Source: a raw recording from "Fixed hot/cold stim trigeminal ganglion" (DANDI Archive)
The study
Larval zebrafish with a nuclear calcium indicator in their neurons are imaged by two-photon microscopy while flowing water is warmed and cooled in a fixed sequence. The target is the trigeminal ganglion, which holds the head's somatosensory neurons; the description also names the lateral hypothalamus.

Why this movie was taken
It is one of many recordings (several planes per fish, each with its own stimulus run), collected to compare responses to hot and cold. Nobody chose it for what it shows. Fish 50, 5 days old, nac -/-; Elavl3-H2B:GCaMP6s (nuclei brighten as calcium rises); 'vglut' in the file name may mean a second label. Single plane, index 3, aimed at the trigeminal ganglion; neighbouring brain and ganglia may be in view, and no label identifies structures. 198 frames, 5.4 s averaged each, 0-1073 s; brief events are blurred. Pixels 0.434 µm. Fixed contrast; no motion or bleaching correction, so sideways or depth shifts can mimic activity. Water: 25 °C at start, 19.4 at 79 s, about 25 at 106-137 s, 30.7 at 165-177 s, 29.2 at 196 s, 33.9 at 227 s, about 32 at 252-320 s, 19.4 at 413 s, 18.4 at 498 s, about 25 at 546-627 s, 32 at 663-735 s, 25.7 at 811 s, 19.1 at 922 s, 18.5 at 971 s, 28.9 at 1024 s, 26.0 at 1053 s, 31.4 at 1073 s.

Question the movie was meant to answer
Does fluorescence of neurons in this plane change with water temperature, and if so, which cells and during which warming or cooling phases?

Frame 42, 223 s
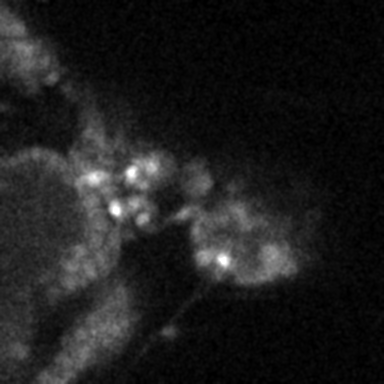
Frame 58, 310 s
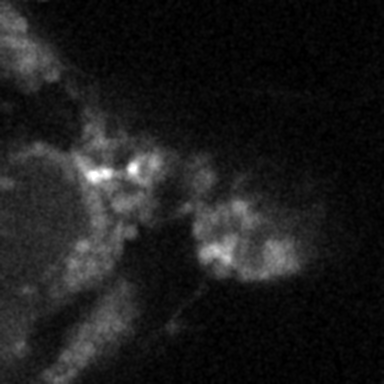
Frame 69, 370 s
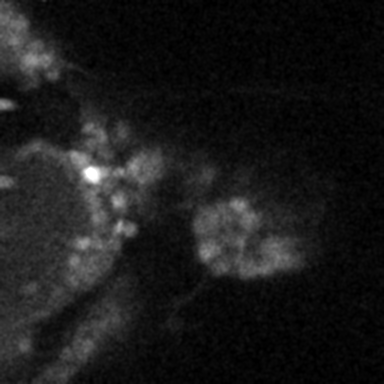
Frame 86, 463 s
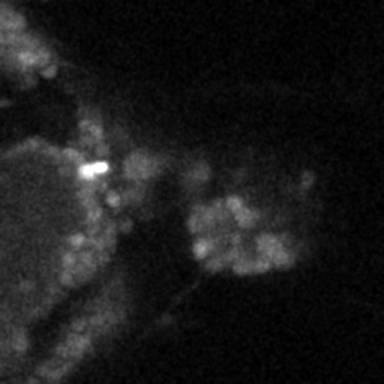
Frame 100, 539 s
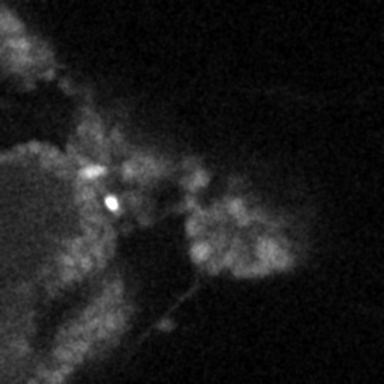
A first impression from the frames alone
A ganglion neuron switches fully on and off while the water stays near 32 °C. Seen: this nucleus is intense at 218-251 s, lost by 261 s, on at 294 and 310 s, on at 664-670 s, off at 703 s, on again around 708-746 s and gone by 757-763 s. The inner lower neuron beside it and the ganglion outline barely change at most of these switches. It was not seen on below 30 °C. Inference: an all-or-none burster close to a thermal threshold, or cycles of adaptation and recovery, fits better than a graded thermometer. Small water ripples missing from the sparse temperature record could also gate it. A trial-averaged or correlation-based analysis would score such a cell as weakly heat-tuned although it is strongly state-dependent.

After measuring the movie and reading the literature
A warm-active ganglion neuron fires in separate bouts
In a baby zebrafish, one nerve cell in a head ganglion lit up in four separate bouts, all while the water was above about 31 °C, yet it was both on and off at the same recorded temperature near 32 °C; whether warmth really permits this activity, and what times the bouts, is not settled.

What could not be tested comes first. The raw temperature and flow log, behaviour and cell identity are unavailable, so the cause is untested. And once the choice of this cell is allowed for, its confinement to warm water is not significant in its own plane (1 of 10 strong peaks, 0.18 expected, p 0.094).

What is seen is solid. One nucleus near a cranial ganglion's lower edge is dark for most of 18 minutes and bright in four clean bouts: 218-251, 294, 664-675 and 708-746 s, at ratios up to 2.8-3.7 over a baseline of 0.84 with noise SD 0.076. Its neighbours and the pattern of the rest of the ganglion stay at their usual level, so this is one cell and not focus, although the tissue moved 2.3-2.5 px at two of the four onsets.

Two details of the first report need correcting. The 310 s event is a patch shared with a neighbouring structure. And the fixed full brightness is partly display saturation: the unsaturated skirt varies from about 44 to 82 between bouts. Abrupt is shown; all-or-none is not.

All 19 clean ON frames lie among the 42 above 31 °C, and none among 156 at or below it. It was on in 6 of 6 frames above 32.5 °C, so a graded trend exists. Yet near 32 °C it was both on and off, and the 681 s offset and 708 s onset have no logged change. The smallest turn kept in the log is 0.53 °C, so small ripples are not excluded.

Other movies are mixed. Warm-restricted cells that switch on the plateaus exceed chance in 2 of 5: fish 81 (3 of 24, p 0.006) and plane 2 of the same fish (1 of 21, p 0.024). They do not in 3 of 5. In fish 81 six cells flicker together (r 0.69-0.95) and correlate 0.26-0.45 with tissue shift, pointing to movement, touch or a shared event. For our cell that correlation is 0.07. Cells in plane 1, a separate run, start in the same frames as ours (12 against 2.6 expected, p 0.01), but that is the best of five tests and plane 1 moved at 664 s.

My best reading, at about 0.7, is that warmth permits firing, with the timing from pausing inside the cell, movement or an unlogged event; these data cannot choose. Chance timing of spontaneous transients, already published for zebrafish trigeminal neurons with cause unknown (PMC10423815), stays at 0.2. Heat-evoked bursting is known in insects, faster or regular. What is left as new is one cell. Deciding tests: long holds at 31-33 °C, paralysed fish, full temperature and flow logs, and volumetric imaging.

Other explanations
1. Unlogged water, flow or pump event at fixed protocol times (0.2, within the 0.7). For: plane 1, a separate run, has 12 cell onsets in the frames of this cell's five plateau events (2.6 expected, p 0.01): 5 at 294 s, 4 at 664 s, 1 at 708 s. Against: p 0.4-1.0 in the other four movies; it is the best of five tests; plane 1 itself shifts 3.8 px at 664 s; the five events include the mixed 310 s one; and 0 of 25 other cells in the main plane start abruptly in these frames.
2. Movement or touch, commoner in hot water (0.2, within the 0.7). For: shifts at 2 of 4 onsets; fish 81's group correlates 0.26-0.45 with tissue shift. Against: 0.07 for this cell on the plateaus, and shifts >1 px at 163, 180, 654, 659 and 686 s bring no bout.
3. Spontaneous transients falling in warm periods by chance (0.2). For: strong spontaneous trigeminal transients are published (PMC10423815); p 0.094 after selection. Against: 19 of 19 clean ON frames above 31 °C.
4. Purely graded thermometer (0.05). Against: both states at the same logged temperature; only a small unlogged ripple with a steep threshold could rescue it.
5. Focus, averaging or display artefact (0.03).

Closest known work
Nearest opened: PMC10423815, larval zebrafish cranial ganglia, GCaMP6s, paralysed: 'strong spontaneous calcium transients in many recordings of trigeminal afferent neurons', source unclear. Same: trigeminal activity without a matching stimulus. Differs: touch and sound, no temperature. Left as new: the bouts of one cell fell only in warm water (1 cell, not significant after selection).
PMC5653240 (opened): Drosophila Class IV heat nociceptors show burst-and-pause firing set by SK channels. Differs: pauses about 0.1 s, 1-s laser, insect.
PMC7016213 (opened): beetle antennal thermo- and hygroreceptors burst above 25-30 °C, also at steady temperature. Differs: regular intervals, insect.
PMC4591370 (opened): mammalian cold receptors burst at steady temperature. Differs: cold, mainly a model.
PMC7272120 (opened): mouse warm-driven C-fibres rise monotonically on ramps; a contrast.
PMC12633415 (opened): trpa1b trigeminal GCaMP6s in larval zebrafish, chemicals at 23-25 °C.
PMC5985529 (heat-evoked swimming in larval zebrafish): not in the open collection, not read; may hold relevant traces.

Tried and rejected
Focus artefact for the plateau switches: rejected. Display saturation as the cause: rejected, the unsaturated skirt switches too, but it removes 'all-or-none'. Averaging: 13 raw frames (5.4 s) are averaged per frame, which cannot create bouts of 33-39 s but hides sub-frame firing and makes short bouts look small and long ones flat. There is no depth projection. The temperature record is excerpted to breakpoints, which could hide ripples below about 0.5 °C. Frame 58 as a bout: set aside. Movement as a common trigger: 0.07 in the main plane. Hidden protocol event: left open. Correlated pixel at the ganglion's left edge (193,237), r 0.73 on local contrast: in raw level r is 0.34 and 0.45 in the two plateaus and it shows no matching steps, so weak co-variation, not a second switcher. Two left-edge cells, (196,204) and (182,214), do vary more slowly on the plateaus. Selection-aware warm restriction: p 0.094 in this plane.

